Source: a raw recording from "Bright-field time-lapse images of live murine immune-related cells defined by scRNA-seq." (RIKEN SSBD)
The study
The depositors filmed single live mouse cells, then isolated each with an automated cell picker and assigned its type by single-cell RNA sequencing. One set covers three cell lines (T cell, leukemia, hematopoietic progenitor); another covers primary blood CD4+ T, CD8+ T and B cells. No treatment, stimulus or control is recorded.

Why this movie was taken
It is one of many recordings in a collection linking the appearance of living cells to their sequenced type; it was not chosen for any event and may be uneventful. This cell was typed as the leukemia line; the lines were apparently imaged as a mixture (inferred from the file name). Greyscale bright field, Nikon Ti2-E, 20x objective, one focal plane, no fluorescent marker; brightness is optical contrast and depends on focus. 30 frames, 1 min apart, 0 to 29 min. The field is a 32 x 32 µm crop, enlarged 4x to 0.08 µm per pixel, with fixed contrast and no frames dropped or averaged. The crop appears to be re-centred on the cell, so travel across the dish cannot be read, and neighbours or debris may shift. Any other cell in view is of unknown type. Medium, temperature and substrate are unknown.

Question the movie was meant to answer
What do the shape, outline and internal texture of a live cell of this type look like in bright field, and do they change over about half an hour?

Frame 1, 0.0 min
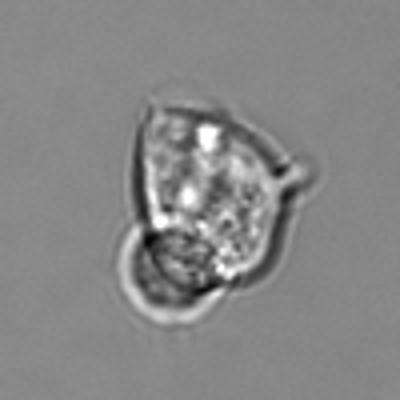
This is a live mouse leukemia cell, a proliferating blood-lineage line, probably filmed among T-line and progenitor-line cells. Its outline reflects a balance: the actomyosin cortex under the membrane pulls toward a sphere, while actin-driven protrusion, substrate adhesion and internal pressure push it out of round. Its texture comes from refractive differences among nucleus, vesicles, granules and lipid droplets. With no stimulus recorded, the movie asks how stable this shape and texture are over half an hour.

At the start the cell, or cell pair, is clearly polarised rather than round. A larger body, about 12 by 14 µm, has nearly straight sides meeting at a corner, as if its cortex were stretched between anchored points, so it is probably partly spread. It extends a short, knob-tipped protrusion from one flank; a bleb or small pseudopod would both fit. Its cytoplasm is crowded with granules and a few strongly refractile bodies, likely vesicles or droplets, and no nucleus can be outlined with confidence.

Pressed against its base is a smooth, rounded body about 8 µm wide with reversed edge contrast, suggesting it sits at another height. It may be a second, smaller cell, or a rounded lobe of the same cell containing the nucleus; one frame cannot decide.

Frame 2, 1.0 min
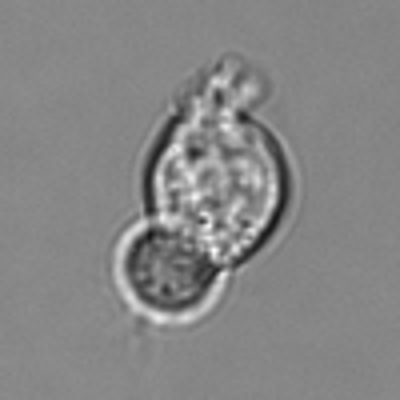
The larger body has rebuilt its surface within a minute: it has drawn in the flank knob, rounded its straight sides into a smooth oval, and pushed out a cluster of small lobes, about 5 µm long, at the end away from the smooth body. Rigid turning alone explains this poorly, because the fine granules remain near the base while the protrusive site has shifted. Probably cortical tension rounded the sides while actin-driven ruffling, blebbing or both became concentrated at one pole. The lobes' knobbly outline fits several small protrusions better than one broad pseudopod, but one-minute sampling cannot separate these mechanisms.

Measured against the faint fixed background of the dish, the smooth body has moved only about 0.5 µm, so it behaves as the attached end while the larger body remodels. Quick rounding does weaken my earlier idea of a cortex stretched between firm anchors on the larger body itself. The large refractile bodies are no longer distinct, so they have moved, changed focus or dispersed. The smooth body stays pressed to the base and looks rounder, with its own granules; a less-spread lobe of the same cell and a second cell both still fit.

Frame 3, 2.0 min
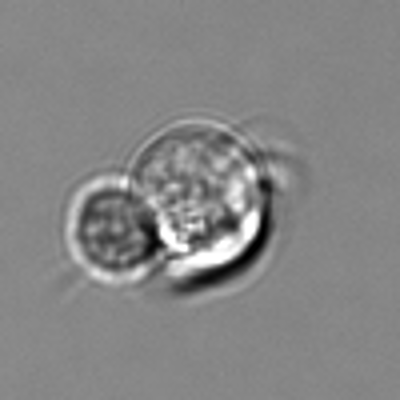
The larger body has swung around a smooth body that holds its place. Its centre sweeps about 5 µm and the pair's axis turns by roughly 35-45°, while the smooth body shifts by less than 0.5 µm on the dish, so this is pivoting about an attached end rather than rolling of the whole pair. Cortical contraction and a change of protrusive direction could drive the swing, as could a loosely held free end being lifted. The larger body has become rounder and most of its lobed pole has gone, with only a faint, blurred projection roughly opposite the smooth body. The lobes may have been pulled in by cortical contraction, tilted out of focus, or both.

On the side between the smooth body and the projection, the larger body's rim is now a thick, strongly refractile crescent, while the opposite rim is thin. That could be a granule-poor bulge of cytoplasm, but tilt could also produce it. Granules remain concentrated near this side. The smooth body keeps its round outline, with a sharp cleft at the contact, as either an adhering cell or a sharply necked lobe would.

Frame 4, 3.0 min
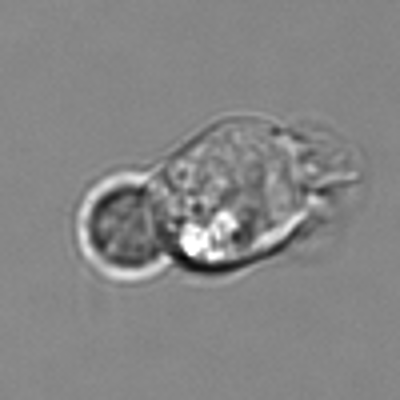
The larger body has re-extended along one axis, with an active protrusive pole at one end and the smooth body at the other. It changes from nearly round to a tapered oval, and thin, folded protrusions about 4 µm long, one with a rib-like edge, now sit where the faint projection was. Membrane ruffles or small lamellipodia, probably driven by actin, fit this better than smooth, round blebs. Because that pole stayed in place, the lobes were probably at least partly out of focus at 2 min rather than fully withdrawn.

The thick crescent has thinned, so any bulge there was short-lived or a tilt effect. Refractile bodies now cluster near the smooth body with small vesicle-like granules, while the protrusive half looks finer-grained. That resembles the front-rear organisation of migrating leukocytes, but the smooth body again stays within about 0.5 µm of its place on the dish, so the cell is stretching away from an attached end rather than travelling. The body's straight upper side now runs almost into the smooth body, while a cleft remains below, so a necked lobe of one cell is as plausible as a separate cell.

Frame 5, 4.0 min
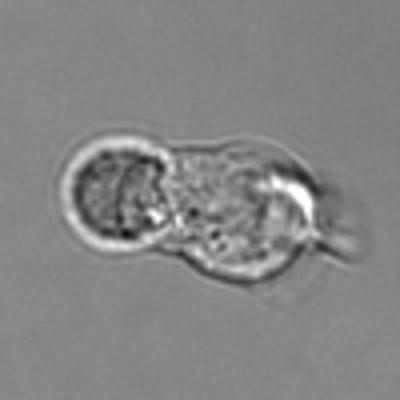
The two bodies are now joined by a broad neck. The larger body has narrowed beside the smooth body and bulges farther out, suggesting redistribution of cytoplasm or cortical tightening around the neck, though tilt may contribute. The deep lower cleft has become a short shoulder. The smooth body has grown from about 8 to 9 µm across; real swelling, inflow and a change of height are all possible.

The smooth body's contact edge is now notched. A curved line crosses its interior, and a small refractile body lies inside its outline. If this is one cell, cytoplasm and vesicles may be entering a large lobe, the line perhaps marking a nuclear edge or old cortex. If two, the larger cell may be creeping over its neighbour, its margin making the line. Overlap could mimic transfer, so engulfment cannot be claimed.

The large refractile cluster is mostly gone, too fast for digestion, so it was probably moved or defocused. The protrusive pole persists, blurred, with one straight-edged projection.

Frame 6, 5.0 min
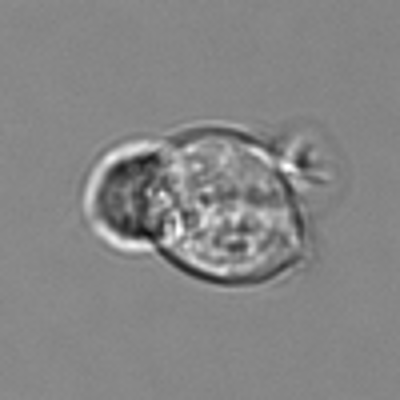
The larger body has contracted back toward a sphere and absorbed its neck, shortening the pair from about 20 to 17-18 µm. Its flanks now bulge beside the smooth body, so the narrowing at 4 min was brief; elastic recoil, cortical contraction or a change of tilt could each restore this shape.

Granular material now covers the inner part of the smooth body, leaving only a smooth cap about 5 µm deep exposed. The edge of that cap lies about as far from its outer end as the earlier curved line, so the line was probably the margin of an overlap or cytoplasmic boundary. A larger cell creeping over its neighbour and a lobe being drawn back into one cell both still fit. The cap is no wider than before, which weakens the case for swelling.

Refractile bodies gather again at the contact, supporting movement or defocus over loss. The protrusive site is now a compact, spiky tuft on one flank, leaving a small corner near the former pole; local actin remodelling or rolling may have shifted it.

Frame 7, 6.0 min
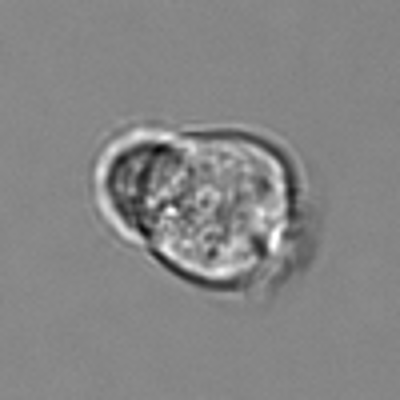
The pair continues to compact, and its two bodies now share an almost continuous outline. Overall length falls from about 18 to 16-17 µm, and the clefts are shallow notches. Cortical contraction or closer adhesion could do this, as could tilt stacking one body over the other.

The smooth body's rim now hooks inward over the larger body at one junction, while the curved internal line persists beside granular material. That supports overlap, but still does not separate a neighbour from a lobe of the same cell.

The larger cell's protrusive site has changed again: the spiky tuft is gone from its flank, and a blurred, folded veil interrupts the rim near the corner left at 5 min. The site shifted by about 60° while the smooth body turned only slightly, so rigid rolling alone cannot explain it; probably actin-driven protrusion retracted in one place and grew in another. Ring-like vesicles, up to 2 µm wide, are now distinct in the cytoplasm, perhaps newly in focus rather than newly formed.

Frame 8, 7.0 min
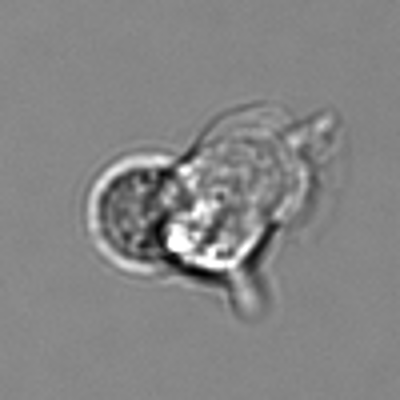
The larger body has abruptly reversed its compaction and is extending on several fronts, which probably reflects renewed actin-driven protrusion and partial spreading. It pushes out a finger about 4 µm long and 2 µm wide, a lumpy projection of similar length farther round, and a low-contrast veil along the flank between that projection and the smooth body. The faint veil and finely textured region beneath it suggest thin, flattened cytoplasm, while the opposite side stays strongly refractile and probably thicker; tilt could exaggerate this.

The finger rises from a corner between two nearly straight sides, recalling the shape at 0 min. Short-lived anchorage or local tension there regains some support, so the cell seems to alternate between rounding and protruding.

The smooth body is again a nearly complete circle about 9 µm wide, with clefts reopened, and it still sits within about 1 µm of its starting place on the dish. Its persistence argues against progressive engulfment or retraction and marks it as the firmly held end. Part of the larger body's edge now bulges toward it around clustered refractile material. Two overlapping cells could look like this, but other leukemia cells in this collection show a similar boundary where a smooth lobe meets the granular body, so a lobe of one cell is at least as likely.

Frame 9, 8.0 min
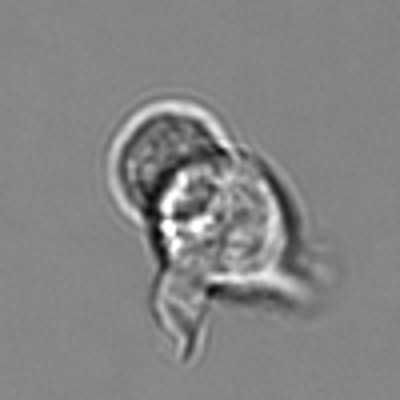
The larger body now concentrates its protrusion into one big arm. It sends out a tapering process about 7 µm long and 4 µm wide at its base, with a folded, pointed tip. The arm is sheet-like and almost free of large granules, which suggests an actin-rich pseudopod or folded lamella rather than a pressure-driven bleb; a stretched, trailing attachment could look similar.

The larger body has also swung by about 60° around the smooth body, which moved less than 0.5 µm on the dish, so the cell again pivots about its held end and does not roll as a whole. The projection opposite the smooth body moved with it, now as a blurred ridge about as far round as before, so the swing explains that shift. The arm lies farther from the smooth body than the finger did, so the finger either broadened and moved along the surface or was replaced. The flank veil is gone, leaving a smooth, refractile rim, probably through retraction or tilt.

Refractile bodies line the contact, where the larger body's edge bulges convexly across the smooth body, whose own rim runs inward at the far junction. Crossing outlines fit a body folded over its own held lobe as well as two overlapping cells.

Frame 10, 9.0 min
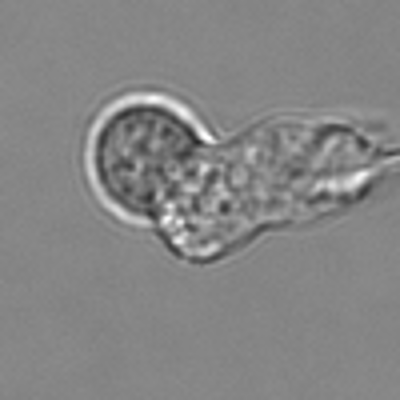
The larger body has abruptly stretched into a long, flattened form, probably by actin-driven extension with renewed adhesion. It now reaches about 17 µm from the junction and is about 8 µm wide, narrowing to a folded tip and a thin thread that leaves the field. The smooth body remains where it was on the dish, so the cell is reaching out from a held end and has not travelled. Migrating mouse T cells also test routes with repeated extensions and retractions around a nearly static rear, or uropod (PMC9090490). The thread could be a leading process or an anchored fibre. The body's lower rim contrast and sharply resolved granules suggest thinner cytoplasm lying more in one plane, though a focus change could contribute.

The 8 min arm is gone. A rounded bulge now occupies that flank beside the refractile bodies, so the arm was probably withdrawn while the ridge opposite the smooth body elongated; the arm sweeping round is possible.

The convex boundary across the smooth body has vanished, and granular texture runs through an open neck about 7 µm wide. This favours one cell with a round, less-spread lobe, although overlapping cells could look continuous.

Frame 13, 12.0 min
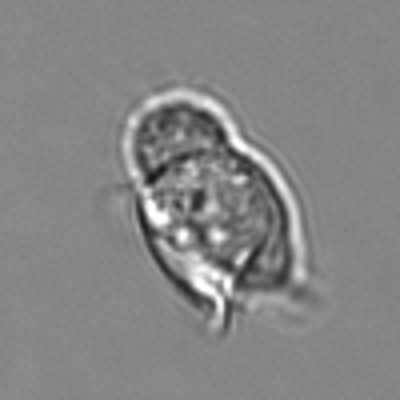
The cell has released its rear and set off across the dish. By 10 min, the part beyond the neck shortened from about 17 to 11 µm, becoming a crumpled, ruffled sheet, while the smooth lobe still held its place. Over the next two minutes that lobe moved about 9 µm per minute toward the larger body, and the whole cell travelled about 18 µm along its own axis with the lobe behind. By 11 min it was a compact teardrop with one pointed corner at the front. Loss of adhesion at the lobe together with actomyosin contraction fits best; passive drift alone would not be expected to follow the cell's axis. The lobe therefore acts as a trailing rear, like the uropod of polarised leukemic cells and other leukocytes (PMC7010256).

In the last minute, the cell raised folded sheets around its granular core and a hooked, spiky tip at its leading end, fitting actin-driven ruffling better than smooth blebbing. Two round refractile bodies, each about 1 µm wide, are now distinct, perhaps droplets or vesicles entering focus.

The convex boundary across the lobe returned at 11 min and persists, so it comes and goes with compaction. A fold where the body overrides its own lobe fits, though two cells moving together remain possible.

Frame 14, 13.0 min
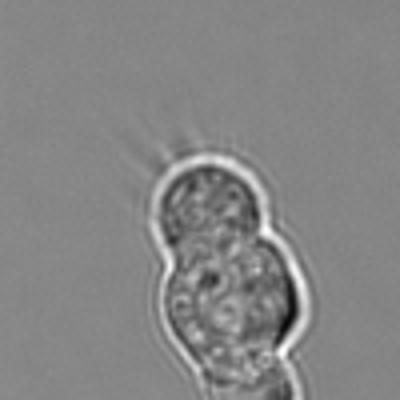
The cell keeps travelling on the same heading, about 5 µm further in this minute, with the smooth lobe trailing, and it has stretched again. Its crumpled sheets have been replaced by a granular middle segment and, beyond a second constriction, a broad, granule-poor process about 7 µm wide that leads and leaves the field. This could be a pseudopod excluding organelles, although another cell at the edge cannot be ruled out. Unlike at 9 min, the rear is moving too, so extension is now part of locomotion. The bright bodies and folds have given way to ring-like vesicles 1-2 µm wide, consistent with flatter cytoplasm in better focus.

The boundary across the lobe has disappeared, and granular texture runs through a neck about 7 µm wide. Its loss in both extensions and return on rounding suggest a lobe that unfolds and is then overridden. Faint strands now fan from the lobe's free, trailing end, so retraction fibres fit better than filopodia. Together, these details favour one polarised cell with a uropod-like rear, although two cells sliding over each other remain possible.

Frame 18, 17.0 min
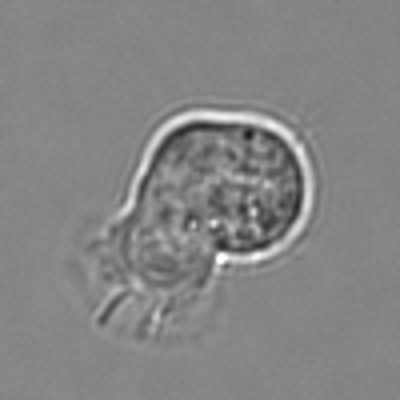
The leukemia cell has stopped, gathered itself up and turned onto a new heading. By 14 min, after about 3 µm more travel, its long process and smooth lobe were both absorbed into a single oval of about 13 by 15 µm. Threads still trailed from the former lobe's end, consistent with retraction fibres on a contracting rear. With no second body in view, one cell is the simplest reading, though exact stacking of two cells is not excluded.

A waist and a ruffled pole appeared by 15 min, and over the next minutes the cell moved about 6 µm toward that side, turning by well over 90°. Its rounded end now trails; the old rear may have been carried round or a new one built. At 16 min a round lobe bulged on this trailing side, while thick refractile bars crossed the middle, probably surface folds since they were gone a minute later.

Now the cell spreads a thin, granule-free fan about 5 µm beyond its narrower granular end, crossed by rib-like folds or microspikes. This fits an actin-driven lamella at the new front, with granules and bright bodies held back in the rounded part. The sharp cleft suggests local cortical constriction.

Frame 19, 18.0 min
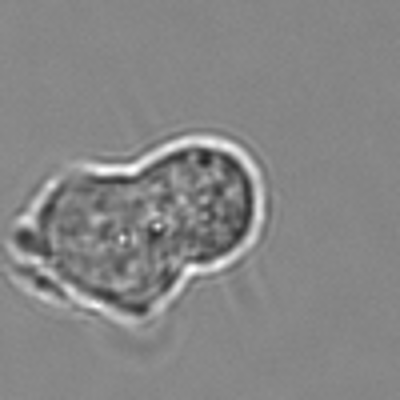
The cell is moving its contents into the territory its thin fan opened a minute ago and has travelled about 3 µm in that direction, so the fan side is the front. Granular cytoplasm now fills a front half about 12 µm across, while the rounded rear has shrunk from about 12-14 to 10-11 µm. The two bright bodies, just beside the cleft at 17 min, now lie roughly 3 µm farther forward on the dish and more widely spaced, while the lower cleft has moved only about 1 µm. Cytoplasm is therefore passing through a nearly stationary waist. A dark spot has kept its place beside the rear rim, so rolling explains little of this. Rear cortical contraction probably pushes cytoplasm through the waist, though forward pulling by adhesions could also contribute.

The waist, now indented on both sides and about 9 µm wide, resembles the constriction ring described in other migrating lymphoid cells. The ribbed fan has largely given way to a thicker, angular margin with a 2 µm knob and a folded edge, suggesting that the sheet was filled, folded back or partly withdrawn. Granules run uninterrupted through the waist, further supporting one cell.

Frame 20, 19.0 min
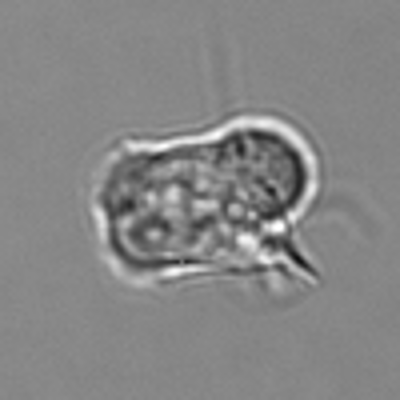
The cell hauls its rear forward faster than its front advances. On the dish the rear end moves about 4-5 µm in this minute and the front margin only 1-2 µm, so the cell shortens from about 20 to 18 µm while travelling about 4 µm. Rear contraction is thus paying for displacement rather than extension. The rear lobe beyond the waist shortens from about 8 to 5-6 µm. The dark spot under its rim, if it is the same one, was about 6 µm behind the upper waist a minute ago and is now only about 2 µm behind it; it moved farther than the waist did, so contents have probably continued forward through the constriction. Actomyosin contraction at the rear would explain this, though tilt may exaggerate the shortening.

The front has exchanged its knob and folded edge for a blunt end. At the lower cleft, the cell has drawn out a straight, tapering spike about 4 µm long. A retraction fibre under tension fits best, but a new protrusion is possible. Refractile material crowds its base, and coarse vesicles 1-1.5 µm wide fill the body, probably gathered by contraction or brought into focus as it thickened.

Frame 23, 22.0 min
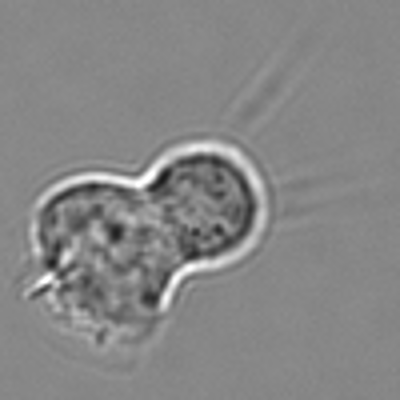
The cell is running: it travels about 18 µm in three minutes, speeding up from about 4 to 8 µm per minute, and keeps the same front-rear order while its shape gathers and re-polarises. By 20 min it had absorbed its rear lobe into a smooth pear shape about 17 µm long. A curved boundary marked off a rear cap at 21 min, and the cap is now a nearly spherical lobe about 9 µm wide behind an 8 µm waist. The forward emptying at 18-19 min was therefore temporary; renewed constriction at the waist probably rebuilt the lobe, though tilt could affect its apparent size.

At its leading end, the cell has spread a faint sheet about 4 µm beyond its granules, fitting an actin-driven lamella. The cleft spike vanished within a minute and similar spikes appeared near the front, weakening the retraction-fibre reading for them; filopodia or folded membrane fit at least as well. Blurred strands fan from the rear back over ground the cell has just crossed, as retraction fibres should. With the boundary gone and granular texture continuous through the waist, one cell remains the simplest reading.

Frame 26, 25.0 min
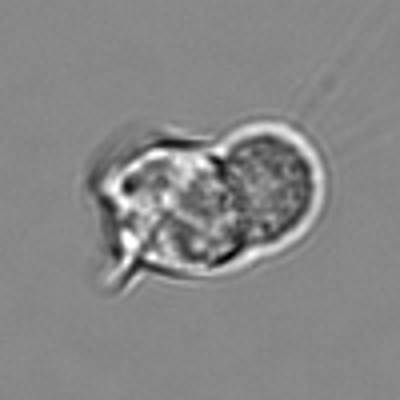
The cell pauses, lunges forward and then withdraws its spread front. It moved only about 1 µm in the minute after 22 min, while it lost the thin sheet and raised a refractile ridge about 9 µm long along one flank, probably sheet folded back as a ruffle. It then jumped about 10 µm forward by 24 min, rear lobe included, as the ridge thinned, and slowed to about 3 µm in the last minute. During that minute the front body narrowed from about 12-13 to 9-10 µm and became strongly refractile. Cortical contraction that thickens and crumples this half fits best, though tilt may add contrast. The front now carries a blurred veil and a straight spike about 4 µm long, so it is still protruding or holding stretched membrane.

The rear lobe stays about 9 µm wide and finely granular, with no clear sign that the front emptied into it. Its main strand keeps nearly the same line on the dish although the lobe has moved away, supporting retraction fibres attached to the substrate at their far ends and drawn out behind a mobile rear. The boundary at the waist returned as the cell gathered, probably a fold, but it keeps two overlapping cells possible.

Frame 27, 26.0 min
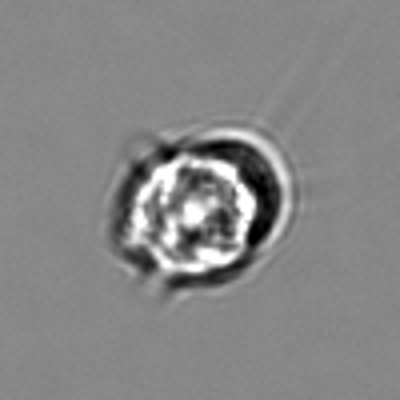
The leukemia cell has abruptly reversed: it has moved about 9 µm back toward its own rear, along the line of its strands, while gathering into a compact, thick form. It shortens from about 19 to 14 µm and widens to about 13 µm. Release of front adhesions with cortical actomyosin contraction fits best, and recoil of the stretched rear fibres could have pulled the cell back; drift of a loosened cell could add to it. The strong refractile ring, about 10 µm across, probably outlines a heaped-up central body. A focus or height change could exaggerate its contrast, and upward tipping could contribute to the shortening.

The front spike is reduced to a blurred stub beside a gap in the outline, so it was probably withdrawn or defocused. The rear lobe now shows only as a smooth crescent roughly 2-3 µm deep, its waist gone. Faint strands still fan from this side along nearly the same line on the dish. The rear edge itself shifted back by several µm, so the front was not simply drawn toward a fixed rear.

Rounding alone does not indicate mitosis or death, since earlier gathering reversed within minutes. The nested outlines fit one folded, contracted cell, but a larger cell riding over a neighbour would look similar.

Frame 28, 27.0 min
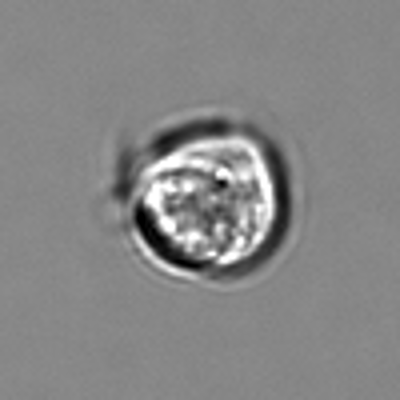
The leukemia cell stays gathered and keeps moving on its reversed heading, about 11 µm in this minute. Such a fast shift while compact and without a clear lamella could include recoil or drift of a weakly attached cell as well as active movement. The whole cell tightens slightly, from about 14-15 to 13-14 µm across, and the strands that fanned from the rear are no longer visible. Because the cell has moved toward their far ends, they probably slackened, recoiled or detached, although defocus could hide them.

The smooth crescent marking the rear lobe is gone from its old side, and a similar, thinner one now lies almost opposite, near the former front and thus on the side that trails in the new direction. A released cell rolling over could carry it there. Alternatively, the rear lobe was absorbed while a new granule-poor bulge formed. Simple turning in the plane fits poorly, because a blurred projection now sits beside the crescent rather than opposite it.

The ragged refractile ring has relaxed into a smoother, rounded-triangular margin around evenly spread granules, with one curved internal line, probably a fold. Less crumpling or a small height change could explain this. The nested outlines still do not exclude two stacked cells.

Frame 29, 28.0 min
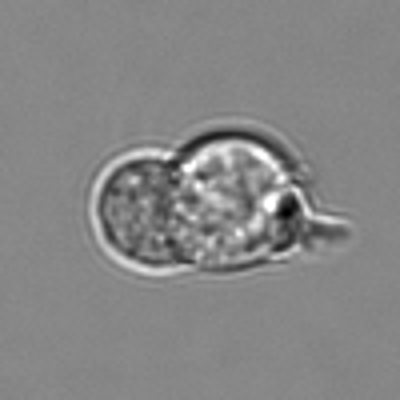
The leukemia cell has unfolded from its compact form and is travelling the other way in its two-part shape, about 9 µm in this minute. It lengthens from about 14 to 17 µm, or about 20 µm with a new process. A round, finely granular lobe about 10 µm wide now bulges from the trailing side, where the thin crescent lay at 27 min, so that crescent was probably the edge of this lobe, tucked beneath or behind the main body. Because it emerged almost full-sized within a minute, rolling and unfolding fit better than building a new bulge, although rapid cytoplasmic flow through the 8 µm waist could also fill one.

Opposite the lobe, at the leading end, the larger body has pushed out a small, folded cap and a blunt process about 4 µm long. Actin-driven protrusion fits this position, but a stretched attachment could look similar. The axis from lobe to process is roughly reversed from 25 min, and the direction of travel has reversed with it, so the cell's working front and rear have exchanged sides on the dish. Rolling after release may have carried the old rear there, or the cell may have repolarised. Granular texture again crosses the waist without a boundary, favouring one cell; a neighbour sliding out from underneath is not excluded.

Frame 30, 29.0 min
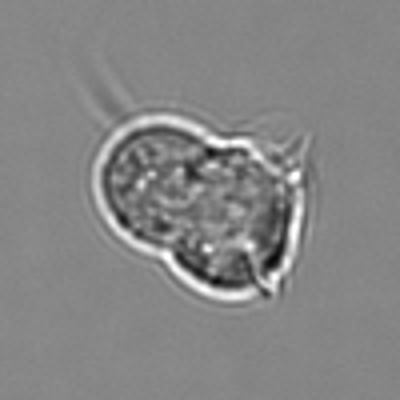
The leukemia cell keeps travelling on its reversed heading, about 7 µm in this minute, in a flatter, more evenly spread two-part shape with the round lobe trailing. At its leading end, an angular front replaces the folded cap and blunt process. A straight, 9 µm edge now spans two corners, one carrying a forked spike 3-4 µm long and the other an inward crease. Cortex stretched between protrusions or brief attachments fits, as does a folded lamella. Both halves now share the same rim contrast and granularity, so they probably lie at a similar height.

A blurred strand about 7 µm long leaves the round lobe's free, trailing end, probably a retraction fibre, although it may only have become visible. It supports this lobe being the working rear, whether it is the old one carried over or a new one. The waist has widened to about 10 µm, with granules crossing it uninterrupted. This favours one cell and argues against cytokinesis, without excluding two.

Over the half hour, granularity persisted while the outline repeatedly gathered and extended and the cell changed heading sharply twice, with no visible division or death.

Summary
This leukemia cell behaves as a polarised amoeboid cell with a ruffling granular front and a smooth, uropod-like rear lobe. Actin polymerisation probably drives its lamellae and spikes, and cortical actomyosin probably pulls them back and narrows the waist; neither was labelled. The crop follows the cell, but a faint fixed background pattern lets its travel be followed.

From 0 to 10 min the smooth lobe, about 8-10 µm wide, held its place within about 1 µm while the granular body swung around it, changed its protrusions and reached out about 17 µm at 9 min. The lobe then released, and the cell travelled about 26 µm by 14 min with the lobe trailing. It gathered into one oval at 14 min, turned by well over 90° and, behind a thin fan at 17 min, travelled about 40 µm more by 25 min, drawing out strands behind it. It then contracted to about 14 µm, moved back the way it had come at 26-27 min and unfolded at 28-29 min, again with a lobe trailing, after about 35 µm of reversed travel. One cell is the simplest reading, and other leukemia cells in the collection show the same rear lobe and boundary; a second, stacked cell is not strictly excluded.

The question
The movie answers partly. Shape and outline changed strongly: the cell alternated between a compact oval (14, 26 min), a two-part form (22, 29 min) and a long extension (9, 13 min), usually within one to three minutes. Its edge carried spikes (5, 22, 29 min), folds (12 min) and thin sheets (17, 22 min). The interior stayed granular, with vesicles and occasional refractile bodies, but their sharpness and position varied; no nucleus was clear. Rim contrast differed between the two parts at 0 and 5 min but matched at 22 and 29 min, so height or focus explains part of the texture change. Much of the shape change accompanies locomotion. One cell cannot define the type: another of this line stayed nearly round.

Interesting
1. The rear lobe stayed put for ten minutes, then released and trailed a cell moving at up to about 10 µm per minute. Migrating mouse T cells similarly test routes around a static uropod before committing (PMC9090490). Confidence is high for the stillness and release, moderate for adhesion as the cause. Imaging adhesion and myosin, and blocking integrins or ROCK, would test it.

2. The cell made two sharp changes of heading, each through a compact form (14, 26-27 min), and each time a lobe ended up at the new rear. The rear strands lay on almost fixed lines on the dish, so their recoil may have helped the second reversal. Confidence is high for the reversal, low for whether the old rear rolled over or a new one formed. Faster 3D imaging with a membrane dye and a rear marker would separate these.

3. Granular cytoplasm passed through a nearly stationary waist into the fan at 17-18 min, and the rear then advanced faster than the front. Rear contraction may pump cytoplasm forward and so move the cell. Confidence is moderate for the flow, low for mechanism. Organelle tracking, labelled myosin and traction imaging would test it.

